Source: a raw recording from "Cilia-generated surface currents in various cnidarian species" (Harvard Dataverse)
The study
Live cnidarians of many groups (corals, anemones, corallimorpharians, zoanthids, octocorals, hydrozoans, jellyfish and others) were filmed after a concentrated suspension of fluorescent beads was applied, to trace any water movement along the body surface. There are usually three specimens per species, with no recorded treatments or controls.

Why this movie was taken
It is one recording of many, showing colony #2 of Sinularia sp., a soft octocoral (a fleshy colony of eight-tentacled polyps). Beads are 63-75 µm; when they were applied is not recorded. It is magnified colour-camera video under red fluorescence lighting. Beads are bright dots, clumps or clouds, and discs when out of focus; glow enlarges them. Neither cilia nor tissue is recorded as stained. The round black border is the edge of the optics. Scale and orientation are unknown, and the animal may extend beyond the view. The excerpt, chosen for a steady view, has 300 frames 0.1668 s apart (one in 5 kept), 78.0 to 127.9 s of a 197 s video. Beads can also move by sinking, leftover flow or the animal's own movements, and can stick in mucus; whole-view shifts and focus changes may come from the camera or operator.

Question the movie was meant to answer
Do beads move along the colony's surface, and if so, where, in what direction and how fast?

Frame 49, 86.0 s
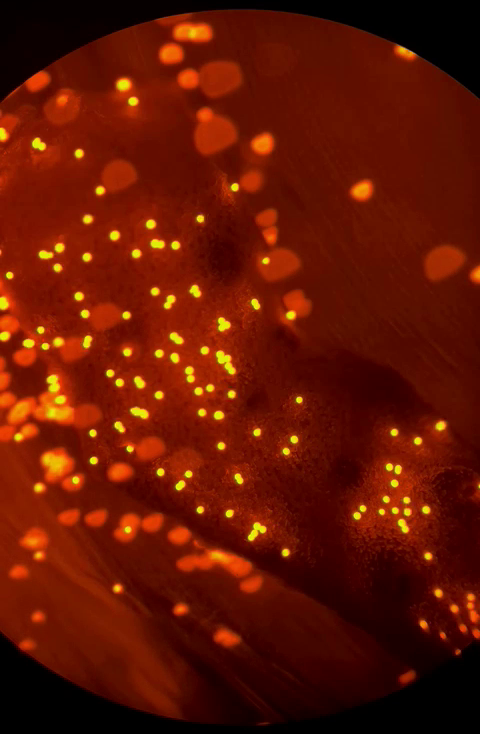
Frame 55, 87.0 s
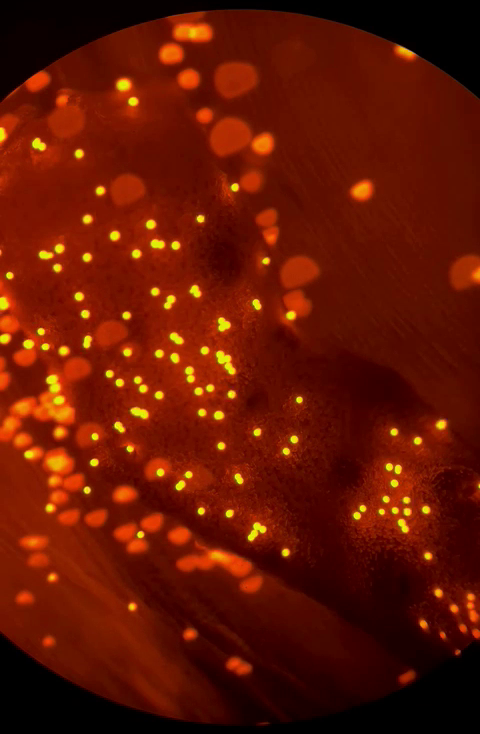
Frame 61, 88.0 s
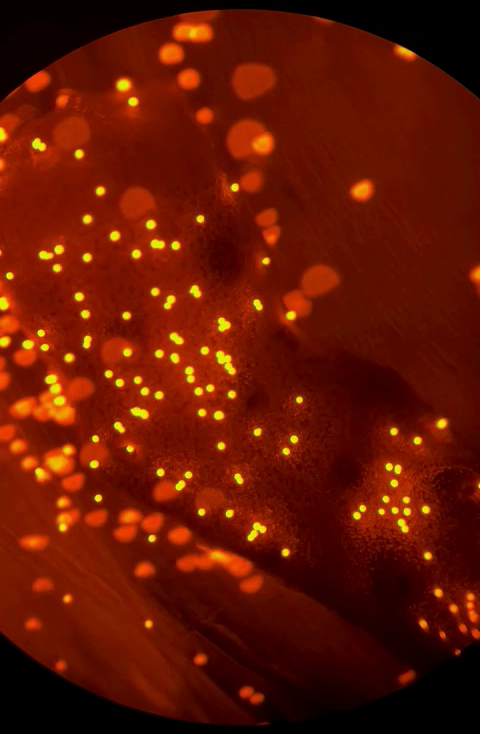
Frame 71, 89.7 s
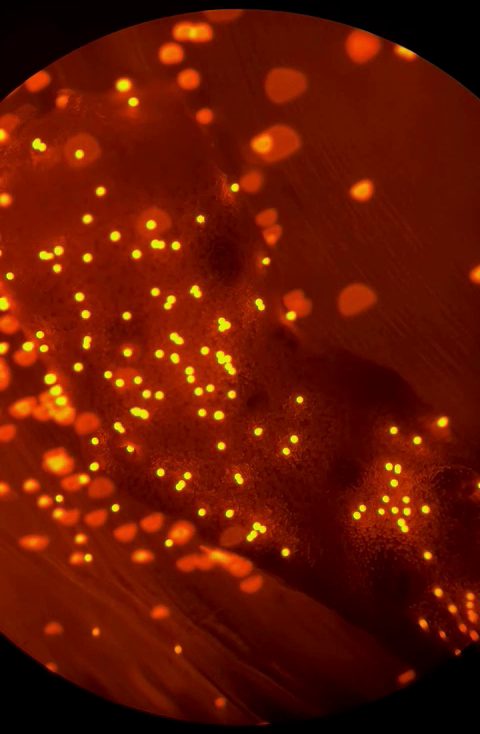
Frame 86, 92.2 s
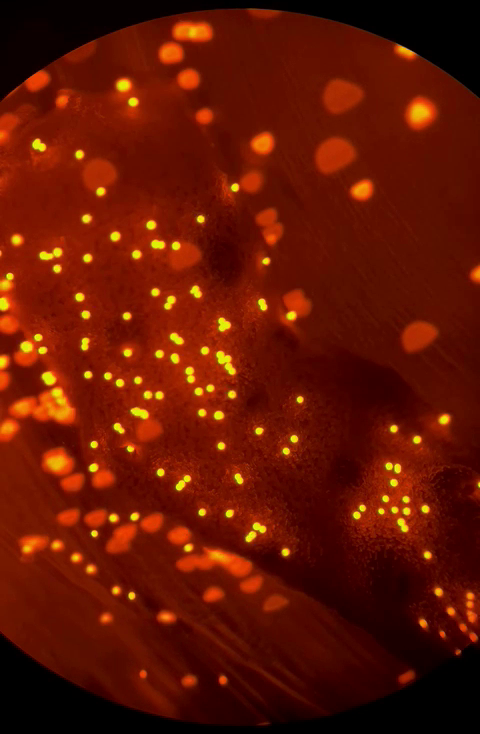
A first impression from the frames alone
Two beads follow the same surface path over the margin, one about 11-12 s behind the other, speeding up at the same place. Seen: two sharp beads near the margin creep at well under one diameter per second for over 20 s. The leader then speeds up at about 113-119 s, loses focus as it crosses the rim, and stops beside the settled row at about 122 s. The follower reaches the leader's 113.5 s and 116.4 s positions at about 124.9 s and 127.9 s, also speeding up and starting to blur. The lag stays nearly constant while water above flows elsewhere at 0.1-0.2 mm/s. Inference: speed here is set by position on the surface, so a fixed slope, a steady mucus sheet or a weak steady surface current is moving beads. Speeding up at the convex edge followed by arrest favours rolling off. Either way, this is repeatable shedding at a fixed site, more specific than general outward creep.

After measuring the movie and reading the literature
Two beads slide off soft coral's edge alike
On one soft coral colony, two of six slowly creeping tracer beads left the edge by the same route about 11-14 seconds apart, both speeding up and going out of focus at the same place, which fits beads rolling or sliding down a slope, although the cause was not tested.

The cause could not be tested here: there is no tilted colony, neutrally buoyant bead or cilia block, and no bead spin can be seen. What remains is one pair of beads in one of three colonies.

That pair is real. Of six beads creeping slowly along the lower margin of this Sinularia lobe, two leave by the same route. The follower stays within 0.55 px on average of the leader's path, against a bead width of 6-7 px. Both speed up around the same bend and lose contrast at the same place. The leader ends as a blurred disc beside the settled row.

Several measurements go against the first reader. The lag shrinks from about 20 s to 14 s and then 11 s, with or without tissue correction. The follower passes the stall zone faster than the leader did. The match in speed (r=0.92-0.93) is less telling than it looks, because a bead on another path gives 0.72-0.76. One creeper, A160, does not speed up in its last stretch. Only the leader's arrest is recorded.

The best reading is that slightly heavy beads roll or slide down a margin that steepens. The source gives a bead density of 1.09 g/cm3 and sinking below 1 cm per minute, and reports neither surface currents nor extending surface cilia in Sinularia. The leader's peak, roughly 50 um/s by inference, is within that limit. Drag from leftover flow is not excluded: a sharp bead 6-14 px away runs the same way at 16-21 px/s. Patchy mucus is not excluded either, though a neighbouring bead that releases alone argues against one moving sheet.

Three of the other four creepers start within about 2 s of each other while the tissue's drift is rising; the fourth started earlier. Sagging tissue may therefore free some beads. This is a coincidence in time, not a shown cause.

The view is a projection. Apparent speed depends on slope, and an apparent stop could be a vertical drop; the excerpt cuts off the follower's end and any later beads. Smoothing makes speeds correlate. Projection, smoothing and excerpting could shape the speed profile and the arrest, but would not easily make two continuous tracks coincide for nearly 40 px.

The nearest mechanism in print is passive, gravity- and shape-dependent shedding in stony corals (PMC8795188). What is left is a small example in a soft coral.

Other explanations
1. Drag by residual overlying flow, as main cause: about 0.13; may also contribute. FOR: a sharp bead crosses the region in the same right-down direction. AGAINST: 6-14 px from the path it does 16-21 px/s, the leader 1-5 px/s there, so height or contact matters. Near-surface shear could produce that difference, so this is not excluded.
2. Moving mucus film: about 0.12. FOR: stall, creep, release. AGAINST: no film seen; neighbour (130,449) stays put until about frame 262, then releases alone. Patchy mucus is not excluded.
3. Tissue sag or contraction as main cause: about 0.08; likely contributes. FOR: tissue drift rises from 0.02-0.05 to 0.15-0.20 px/s, and 3 stalled beads (A160, C, B180) pass 2 px of movement at frames 149, 152, 159. AGAINST: D moves earlier (frame 83); tissue is 5-25 times slower than the beads; the pair's speeds are anticorrelated at equal times.
4. Ciliary current: about 0.02; contradicted by source staining and flow results, though not on this specimen at this site.
5. Camera drift or identity swap: rejected.

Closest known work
PMC13111671 (opened, passages): same dataset and genus; no surface flow and no surface cilia. It does not, in what I read, describe passive creep at an edge.
PMC8795188 (opened, passages): nearest for mechanism. Passive shedding depends on morphology, skeleton, turbulence and gravity; particles tend to fall off branches passively. Different animal (stony coral), no single-particle tracks.
Left as new: one tracked pair in one soft coral colony sharing an exit route; no new principle.
PMC9473484 and PMC13319206: openings seen in search only; active mucus or ciliary transport.

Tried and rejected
- Near-constant lag over the whole span: rejected.
- Speed set by position alone: rejected.
- Speed correlation as strong proof: weakened; an unrelated bead gives 0.72-0.76.
- Disc shape to tell above from below focus: inconclusive, most crops missed the overhead beads.
- Drift or tissue motion producing the tracks: too slow.
- First lag script crashed and was rerun. Reference bead (130,449) detaches at about frame 262 and was extrapolated.
- Other path-sharing pairs, upper left (15-24 px, r -0.95 to 0.16): crowded pile, identities unsafe; they also do not support repeatable speed.
- Spin: no usable texture.

